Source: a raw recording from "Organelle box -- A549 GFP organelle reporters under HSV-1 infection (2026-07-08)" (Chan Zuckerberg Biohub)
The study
Live A549 human lung adenocarcinoma cells, each well carrying one GFP-tagged organelle marker, are left uninfected or infected with mCherry-tagged herpes simplex virus 1 (HSV-1) at MOI 3 and imaged on a spinning-disk confocal.

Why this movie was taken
It is one of 32 infected fields (wells B3, C3) with this marker; 18 uninfected fields (A3, D3) are the controls. It was not chosen for what it shows. Top left: GFP-TOMM70, mitochondrial outer membrane, a maximum projection that may miss part of the cells' depth. Top right: label-free phase, one plane, reconstructed from brightfield. Bottom left: viral mCherry, which fills infected cells, one plane. Bottom right: Hoechst (DNA), one plane. Seven frames, at 0, 3, 6, 9, 12, 15 and 18 h after virus was added; 0.351 µm per pixel. Contrast is fixed, fluorescence is shown with gamma 0.7, and the brightest parts can saturate. Bleaching, drift and focus are not corrected. Cells can move, divide or detach unseen between frames, and fields of one well may overlap.

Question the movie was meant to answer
Do the mitochondrial marker, cell shape, viral mCherry and nuclear DNA stain change over 18 h after virus is added, and if so, when and in which cells?

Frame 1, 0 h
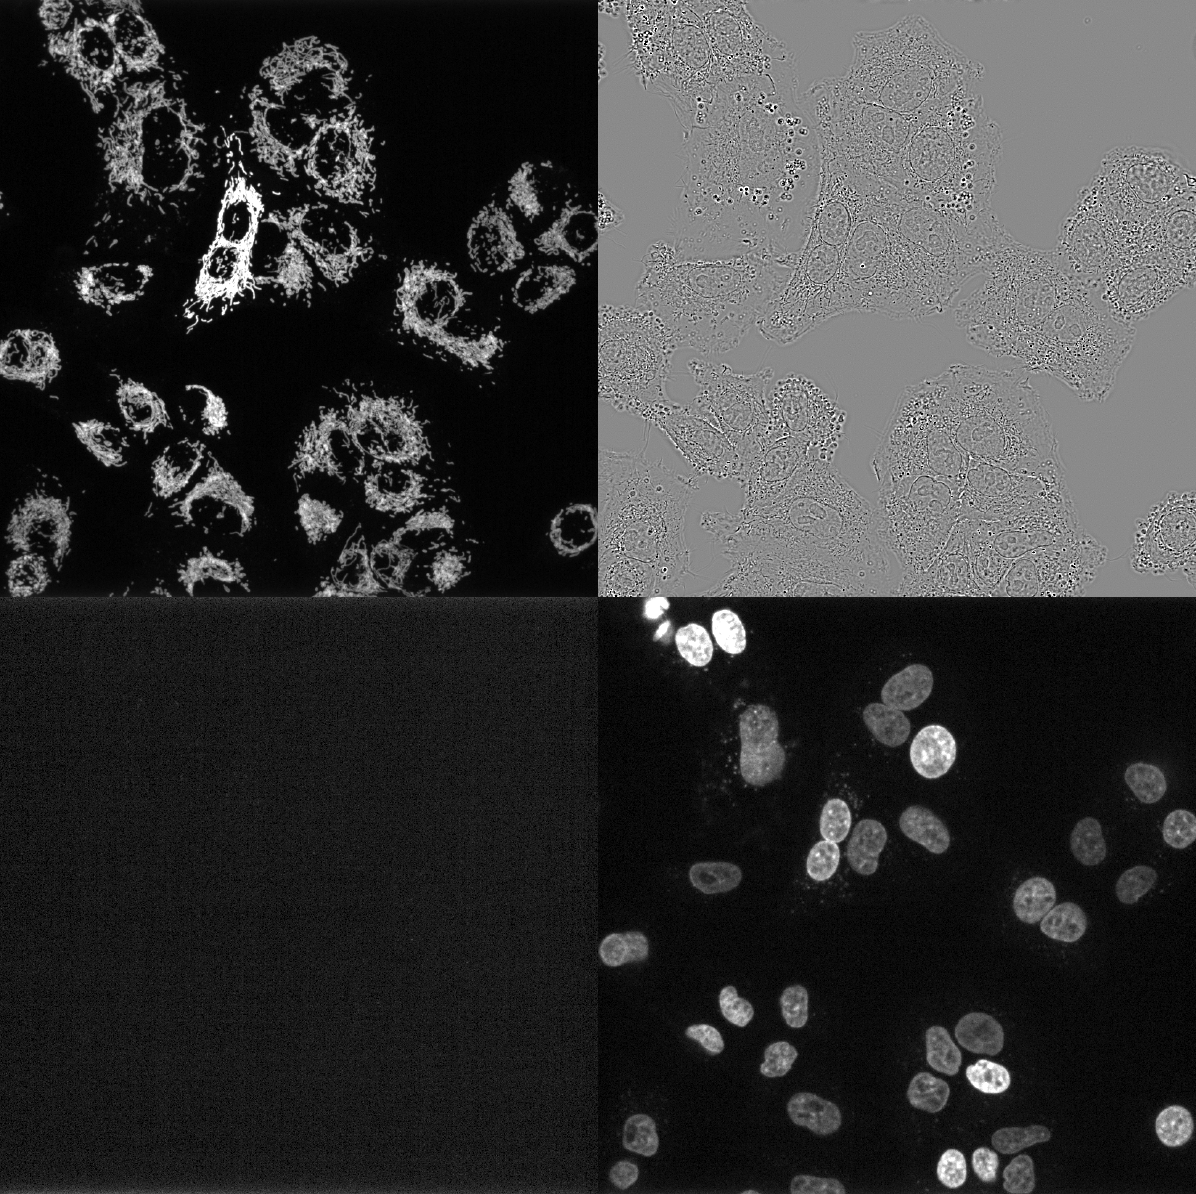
These A549 lung adenocarcinoma cells are the host before any detectable viral gene expression. They sit in flat, spread epithelial islands with bare substrate between them. GFP-TOMM70, a receptor that helps bring proteins into mitochondria, marks the outer membrane, so it shows where the mitochondria lie and how they are shaped. Threads and short rods crowd around each nucleus and thin out toward the cell edge, as expected where fusion, fission and microtubule transport are in balance. Two adjoining nuclei sit in one far brighter network with no clear cell border between them in phase, so this is either a binucleate cell or a tight pair of sisters that expresses more tagged protein.

HSV-1 must fuse with the cell, send its capsid along microtubules to a nuclear pore and release its DNA into the nucleus, where viral genes are expressed in a cascade and the genome replicates. At MOI 3, random delivery would nominally reach about 95% of cells. The mCherry panel holds only background, so no cell yet makes detectable reporter; this cannot tell whether virus has already entered.

Most nuclei are smooth ovals with textured chromatin, though Hoechst brightness varies between cells. Two compact, very bright bodies lie close together at the upper-left edge, which fits the separating chromosomes of a dividing cell; condensed dying DNA is less likely. Some cells already carry clusters of round vesicles or droplets, so these are a baseline trait.

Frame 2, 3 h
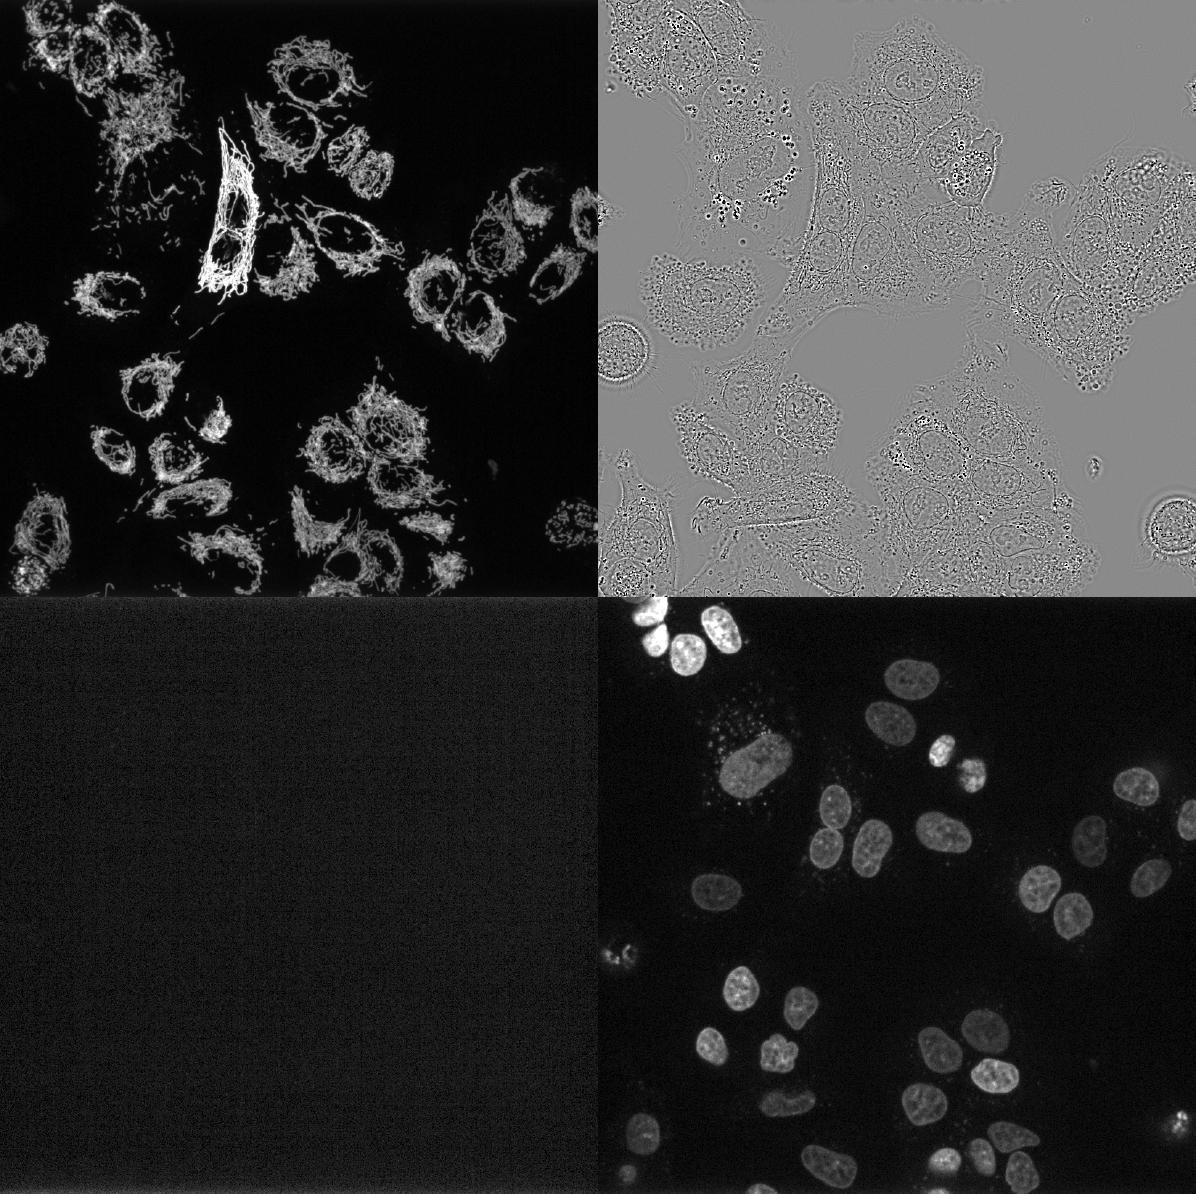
The host cells are still cycling, and their mitochondria have become longer. Many of the short TOMM70-marked rods of 0 h are now continuous threads wrapping the nuclei, most clearly in the bright pair, so the balance has probably shifted toward fusion. Free mitochondrial ends, counted per length of network, fall by roughly a tenth across the field. Two other infected fields also lengthen while three uninfected fields barely change, so an early effect of virus, or a stress response to the inoculum, is likelier than recovery from imaging. Elongated mitochondria have been seen by 4 h of HSV-1 infection in fibroblasts [PMC11045090]. There is still no detectable mCherry, though entry and immediate-early gene expression may be under way below detection.

In the upper island, one large, Hoechst-bright nucleus has been replaced by two small nuclei, each with its own mitochondria, so that cell most likely divided. The compact bodies at the upper-left edge have likewise become two small interphase-like nuclei. Two edge cells have rounded up over clumped DNA, and the right-hand one has punctate mitochondria; this fits mitosis, when fission breaks up the network, although early death is possible.

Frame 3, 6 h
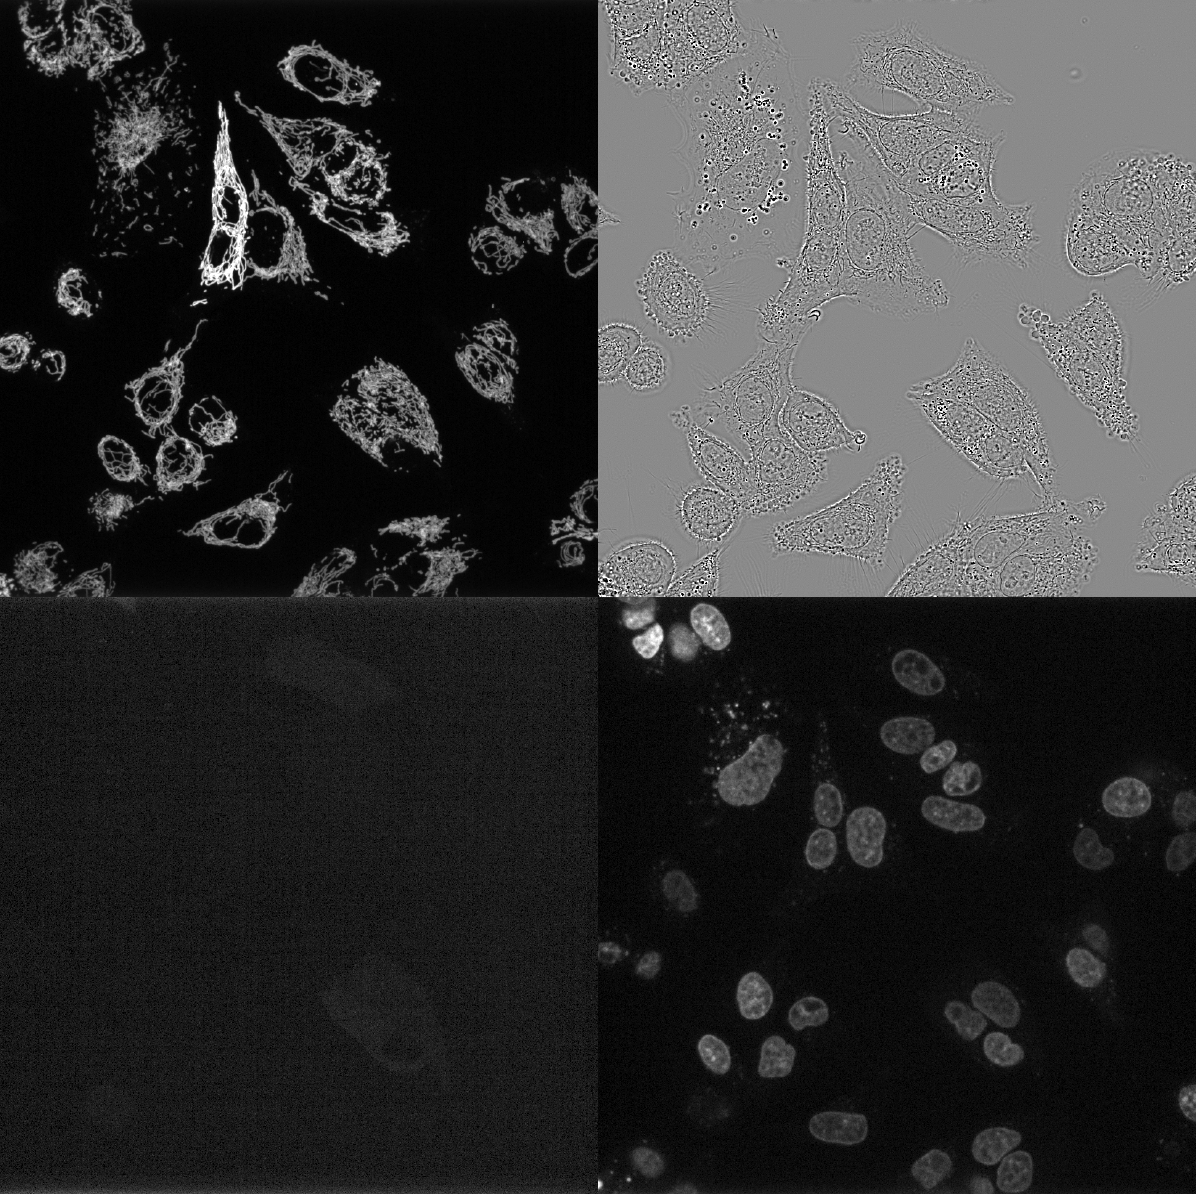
The first cells have begun making detectable viral reporter, and the first nuclei are being reorganised. mCherry rises just above background in the top cell, in a lower-right cluster that held three cells at 3 h and in a rounded lower-left cell, with a barely detectable haze in the upper island's right-hand cells. Viral gene expression therefore varies widely, perhaps with entry time or dose.

Large Hoechst-dark spaces have opened in a few nuclei, including the top cell, one recently divided cell and a reporter-negative cell below the bright pair; the top cell and the negative one were evenly textured at 3 h. This fits early replication compartments, which displace chromatin from about 4 h in other cells [PMC6832731], and in the negative cell it comes before detectable mCherry.

In the cluster, three separate perinuclear networks have become one dispersed field of shorter, denser mitochondria around three nuclei. Fragmentation, cytoskeletal rearrangement, fusion or overlap could explain this. Most other cells keep long, looping threads, as does the top cell, so early reporter does not predict fragmentation.

Many cells are retracting, with wider gaps and one left-hand cell trailing fine retraction fibres, whereas cells in uninfected fields keep spreading. Reporter-negative cells retract too, probably from undetected infection or exposure to the inoculum.

The rounded left-edge cell is now two small cells, as after mitosis, though two nuclei already overlapped there at 0 h. At the right edge, small respread cells with long threads make death unlikely.

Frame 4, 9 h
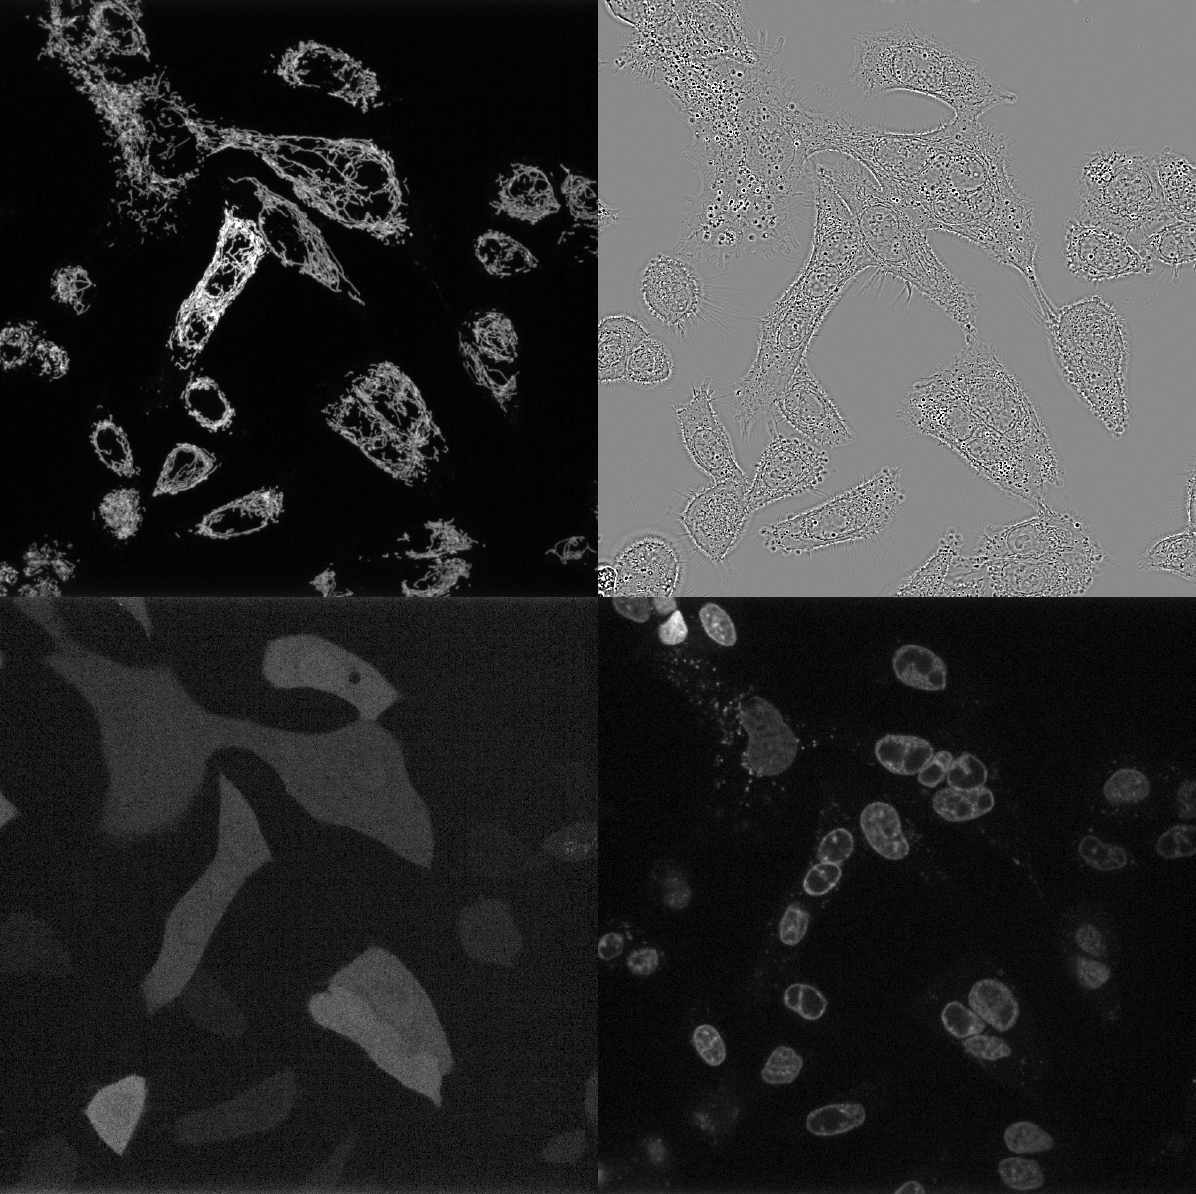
Infection has moved from faint reporter expression to open viral takeover, and some neighbours appear to be fusing. mCherry now fills many cells at very different levels, brightest in the small lower-left cell that showed only a hint at 6 h. The Hoechst-dark spaces that a few nuclei had at 6 h have enlarged and spread to many more, with chromatin at the rim or in narrow bands, as expected when viral replication compartments expand; weakly positive cells show this too.

In the upper island, nuclei have gathered inside one mCherry outline and one long mitochondrial network, joined to the large vesicle-rich cell; the two lobes carry the same mCherry level, as freely mixing cytoplasm would. The bright pair now shares its network with a third nucleus, probably from the dim cell below. HSV-1 glycoproteins can drive such fusion, though overlap remains possible. An adjoining reporter-negative cell keeps its own network. In the lower-right cluster a sharp mCherry border sets one nucleus apart, but the brighter side is evenly filled and holds the other two, so two of the three cells may have fused.

Mitochondria do not respond uniformly: the top cell and a weakly positive cell have shorter pieces, while the island keeps long threads.

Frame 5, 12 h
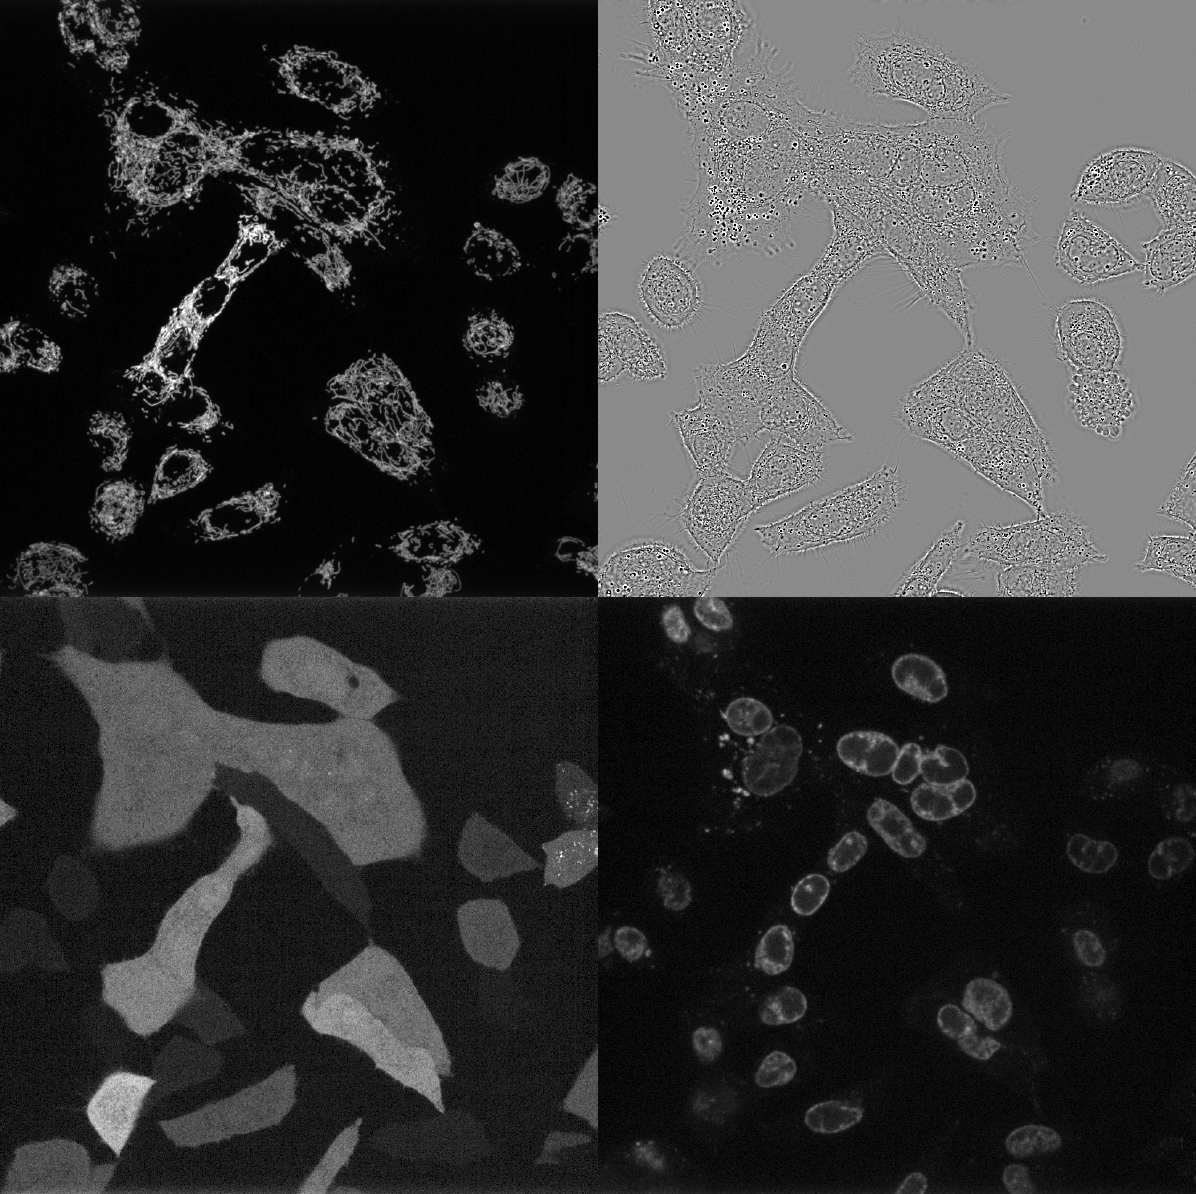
Viral gene expression is still rising, and the cells' different mCherry levels now show which cytoplasms remain separate. The vesicle-rich cell and right-hand lobe form one nearly evenly filled mCherry mass, as expected of a syncytium. A second nucleus now lies beside the large kidney-shaped one, with mitochondria gathered around both; it may have come from a fused neighbour at upper left. The elongated cell below has become weakly positive behind a sharp mCherry border, so it has not freely mixed with the island. The same kind of border still isolates one nucleus of the lower-right cluster, while the brighter body beside it holds two nuclei and is evenly filled, which fits partial fusion.

TOMM70 threads in the island's right lobe are now shorter and more scattered, and free mitochondrial ends rise again across the field, suggesting that fragmentation has begun. The strongly positive lower-right cluster nevertheless keeps long threads, so reporter level alone does not set mitochondrial shape.

Near the right edge, a cell with little or no reporter is blebbing over compact mitochondria, a sign of stress or cortical contraction that need not mean death. Two neighbours carry mCherry puncta, and a few small ones have appeared in the syncytium's right lobe, perhaps viral assemblies or endolysosomal cargo.

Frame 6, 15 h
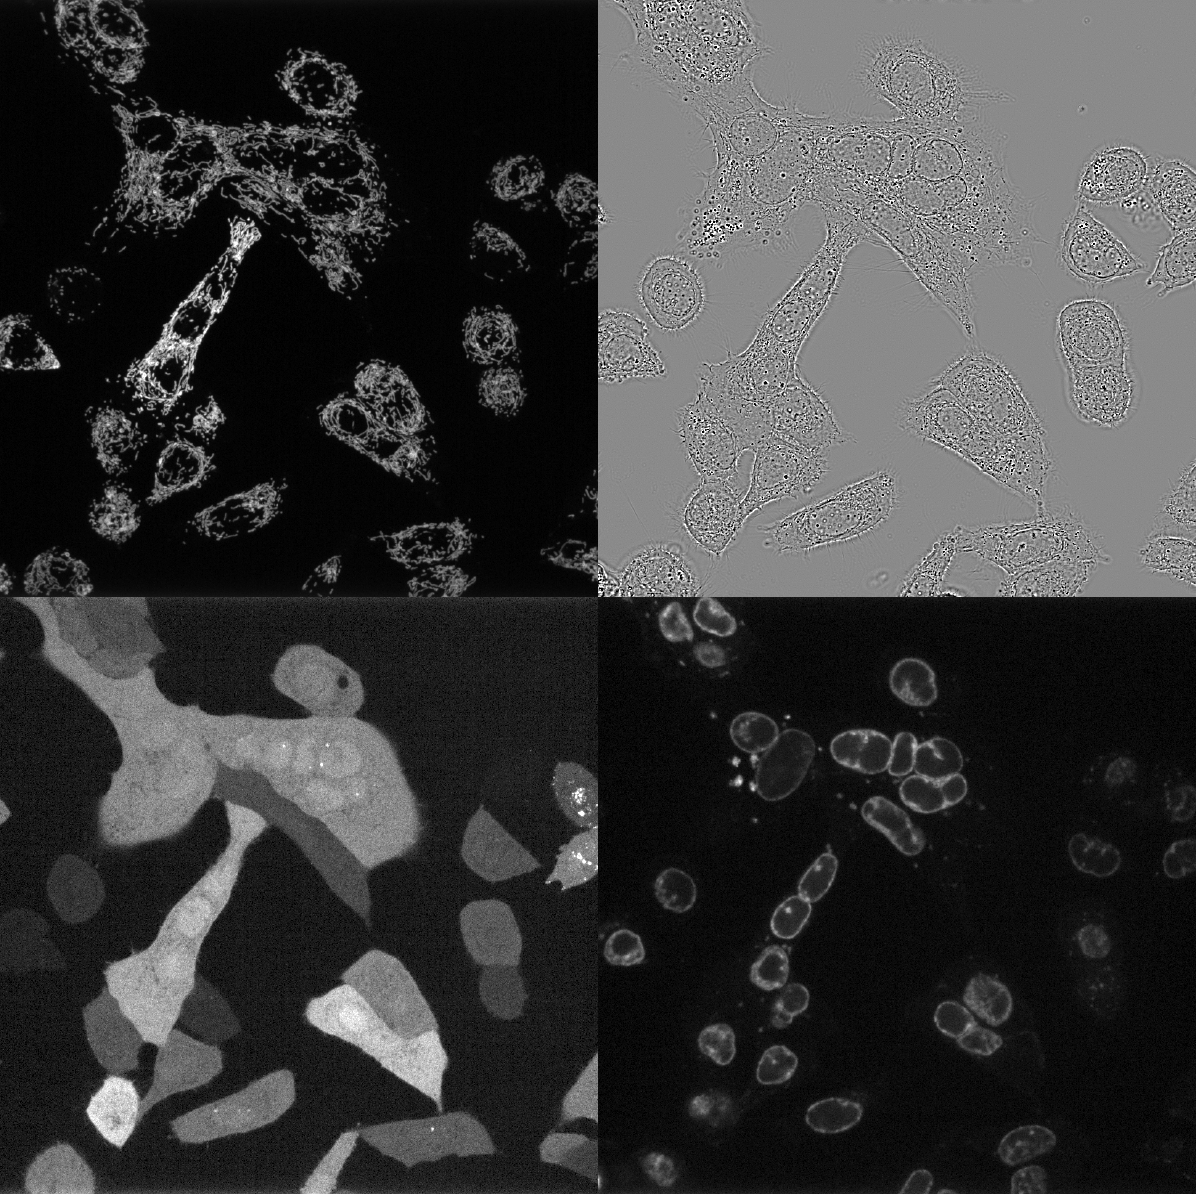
Infection is now late in many cells: the nuclei are being remodelled and the cell bodies are drawing in. In the syncytium's right lobe, the bright-TOMM70 chain and the brightest lower-right body, mCherry is stronger over nuclei than cytoplasm, by about a quarter in the last two. The reporter may be entering nuclei, or organelles and thinning cytoplasm may dilute it elsewhere. Hoechst is often reduced to a thin rim, and the large kidney-shaped nucleus is nearly even and dim, consistent with further expansion of replication compartments.

The chain's nuclei have moved closer together, as expected if they share one cytoplasm. The top cell has retracted, gathering its mitochondria around the nucleus. In the lower-right cluster, the brighter body still holds two nuclei at one mCherry level beside a separate, dimmer neighbour, so fusion there is at most partial.

The mCherry puncta near syncytial nuclei have become more conspicuous and those in the right-edge cells have enlarged. One weakly positive left-hand cell has lost most of its remaining TOMM70 signal, far beyond the slight fading elsewhere, through protein loss or a depth change. The blebbing right-hand cell is now smooth and mCherry-positive, so its blebbing was reversible.

